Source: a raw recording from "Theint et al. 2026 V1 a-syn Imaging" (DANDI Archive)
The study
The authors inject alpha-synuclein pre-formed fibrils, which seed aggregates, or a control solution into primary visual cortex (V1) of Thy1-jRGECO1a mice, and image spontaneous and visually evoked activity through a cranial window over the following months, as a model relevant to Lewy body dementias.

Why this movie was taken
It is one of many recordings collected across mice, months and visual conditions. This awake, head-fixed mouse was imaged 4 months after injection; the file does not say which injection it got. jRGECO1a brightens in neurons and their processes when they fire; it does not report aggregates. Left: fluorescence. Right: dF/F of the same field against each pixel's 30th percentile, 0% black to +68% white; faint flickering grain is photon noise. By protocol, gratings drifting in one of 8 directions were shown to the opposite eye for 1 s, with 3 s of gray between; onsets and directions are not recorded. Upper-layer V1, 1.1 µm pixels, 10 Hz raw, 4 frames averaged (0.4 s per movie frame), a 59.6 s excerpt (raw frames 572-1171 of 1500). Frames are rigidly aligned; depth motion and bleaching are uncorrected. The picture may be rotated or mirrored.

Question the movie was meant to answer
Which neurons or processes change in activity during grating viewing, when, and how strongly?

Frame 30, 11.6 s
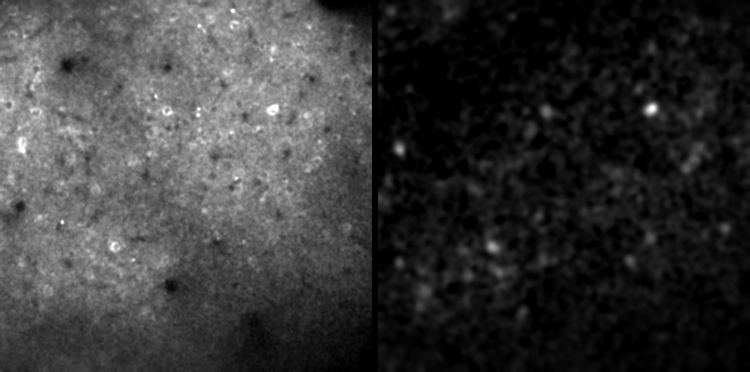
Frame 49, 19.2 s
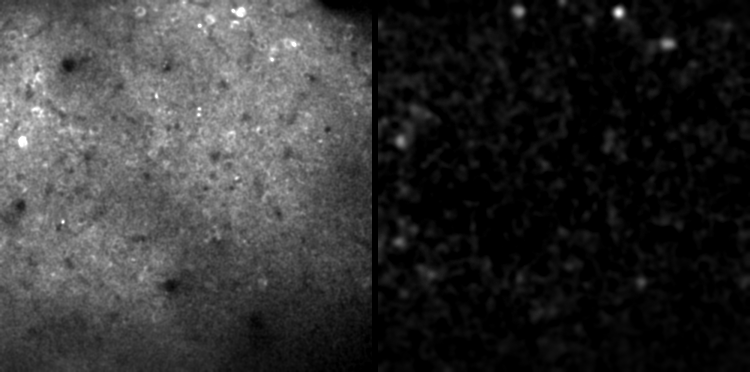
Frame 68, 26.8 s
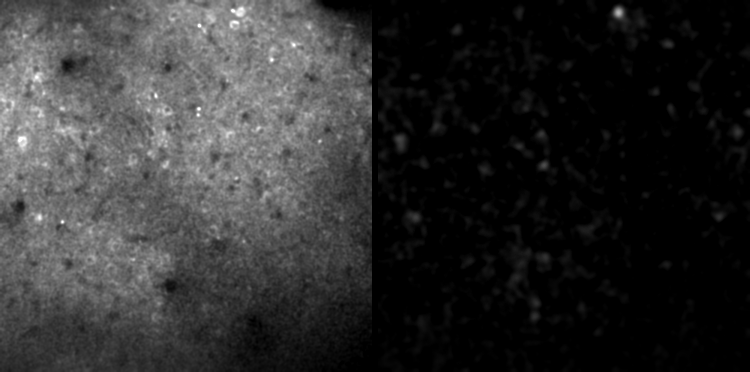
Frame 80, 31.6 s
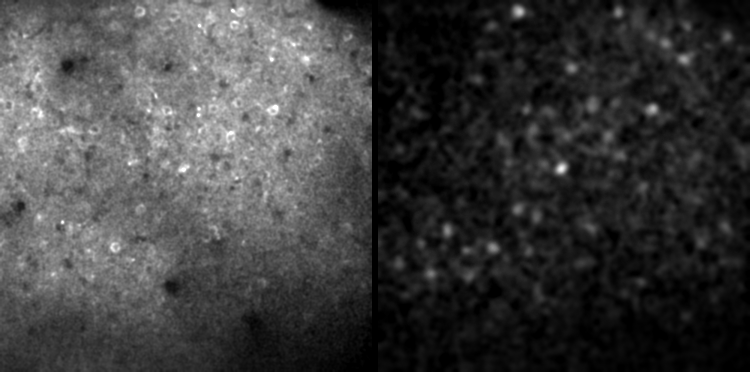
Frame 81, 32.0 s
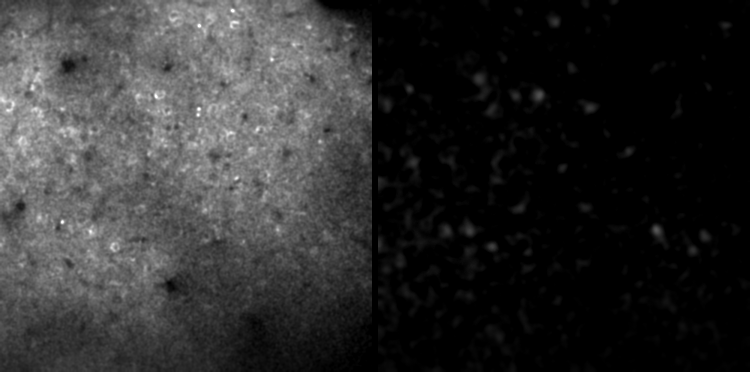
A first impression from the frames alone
The same dispersed trio of neurons is active together about 40 s apart, at different points of the stimulus cycle. At 11.6 s these three somata are among the few active spots. The same three positions are co-active again at 52.4 and 54.4 s, and weakly at 56.0 s, while most other active cells differ. Modulo the 4 s cycle these times fall at about 3.6, 0.4, 2.4 and 0.0 s, so one grating response with a fixed delay does not explain the co-activity. It may be a recurring ensemble or a shared arousal-related state on top of visual drive. The match comes from comparing positions in the displayed frames. Two of the cells are often active, so chance overlap must be tested.

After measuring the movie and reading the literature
Two visual neurons, not three, share activity
Of three scattered visual-cortex neurons said to fire as a group, only one pair shares activity clearly beyond its timing in the grating cycle, and shared visual preference or a shared brain state would explain it without a special ensemble.

What cannot be tested comes first: grating directions, running and pupil are not in the file, so the cause of any shared activity is inferred.

The three cells are real and two of the four flagged moments, 11.6 and 52.4 s, hold up for all three. At 54.4 s the lower ring cell (A) is marginal and at 56.0 s only the side cell (C) is clear. C abuts another soma with a different time course, separated here.

The trio is not shown to be a unit. All three exceed 3 noise units together in 4 of 150 frames (0.6 expected, p = 0.017), but in only 1 at a stricter threshold (p = 0.21), and the trio was picked by eye. A and C overlap at chance (held out p = 0.33). Triples recurring 30 s apart are not unusually common (40; shuffled 95% limit 52), although triples sharing several frames are (486 vs 128).

One pair of the three survives. The upper ring cell (B) and C correlate at 0.56, and at 0.46 in the 12 of 15 cycles without a flagged frame (p = 0.0002), where A-B and A-C do not reach significance. This pair is not exceptional: 34 pairs do as well, and the best of 15,133 shuffled pairs typically reaches 0.58. Distant correlated pairs exceed chance in all five movies.

The reader argued that the times fall at different stimulus phases. A cycle wraps, so 3 of 4 lie within 0.8 s; one, 54.4 s, does not. A 4 s rhythm appears in 3 of 3 grating movies and 0 of 2 spontaneous ones. Here 58 of 188 cells follow it, including A and C but not significantly B (p = 0.10). Eight of nine joint B-C frames fall in one half of the cycle, a half chosen afterwards. The clock alone is too little: the correlation is 0.54 after removing the mean cycle. B and C are strong on the same cycles (r = 0.69 over 14), as shared direction preference, arousal or gain would give.

Could processing produce it? Four-frame averaging widens coincidences to 0.4 s but equally in shifted controls. Traces came from the 8-bit left panel; the few clipped pixels affect height, not timing. Alignment shifts were at most 0.4 px. Sharpness correlates with B (0.40) and C (0.28), so a small focus contribution remains possible. The excerpt is 600 of 1500 raw frames; seven joint bouts are few.

Grating-related coactive V1 groups are established (PMC11015011; PMC8376248). The source paper could not be read. Treatment is unknown, so nothing follows about alpha-synuclein.

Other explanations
1. Shared arousal, running or trial gain of B and C: about 0.3. For: both rise together at 52-56 s and correlate after removal of the mean cycle. Against, weakly: partial r stays 0.54 given global brightness and the population mean. No behaviour data, so untested.
2. A recurring ensemble of three or more cells independent of the stimulus: about 0.05. For: triple overlap p about 0.02; cell triples sharing at least 4 active frames 486 vs 128 in shuffles; at least 6 frames, 80 vs 10. Against: AC at chance; triples recurring at least 30 s apart 40 vs mean 19, 95% limit 52; the rest of the population at frame 30 resembles frame 137 at 0.00 and frames 132 and 141 at about 0.2, against a 99th percentile of 0.27.
3. Chance, including BC: about 0.1. For: picked by eye, and r = 0.56 is within what the best of all shuffled pairs reaches. Against: the held-out BC correlation in 12 cycles, p = 0.0002; one flagged event's tail (frame 31) remains in that set, but not in the windowed test (r = 0.42).
4. Focus, motion, neuropil or light leak: about 0.05. For: B and C correlate with the sharpness index at 0.40 and 0.28. Against: shifts at most 0.4 px, and r with local neuropil of B 0.31 and C 0.13; local background was subtracted.

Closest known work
Nearest: PMC11015011 (opened, passages). Same: groups of coactive V1 neurons recurring during drifting gratings in eight directions in awake mice, orientation selective. Differs: stimulus times known, five-minute sessions, 12 mice. 
PMC8376248 (opened, passages): V1 ensembles in spontaneous and evoked activity, detected with the same circular-shift test. Differs: single direction, up to 46 days.
PMC5519560 (opened, passages): cell-to-cell noise correlations during gratings in mouse V1 drop only about 23% at 200 µm. Differs: pair averages.
PMC8643497 (opened, passages): raised pairwise correlations during whisking in somatosensory cortex of fibril-seeded mice. Differs: other area; treatment of our mouse unknown.
PMC4460189 (abstract only): correlated subnetworks in mouse V1.
Left as new: nothing beyond one further example pair.

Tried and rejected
Focus or motion as the main cause (residual correlations with sharpness listed under rivals). Population event onsets folded at 4 s: R = 0.115, no better than other periods, a negative result against the clock, whereas cell spectra and the block-jitter test showed it. C's event peaks: Rayleigh p about 0.04; A's 0.09, B's 0.49. Fixed 32 s direction sequence: similarity 0.059, not above other lags. Replay of the whole frame-30 pattern: weak. Not available: the other 900 raw frames, direction, running, pupil. My earlier wording that most joint activity of all cells sits at one phase was narrowed to BC counts.

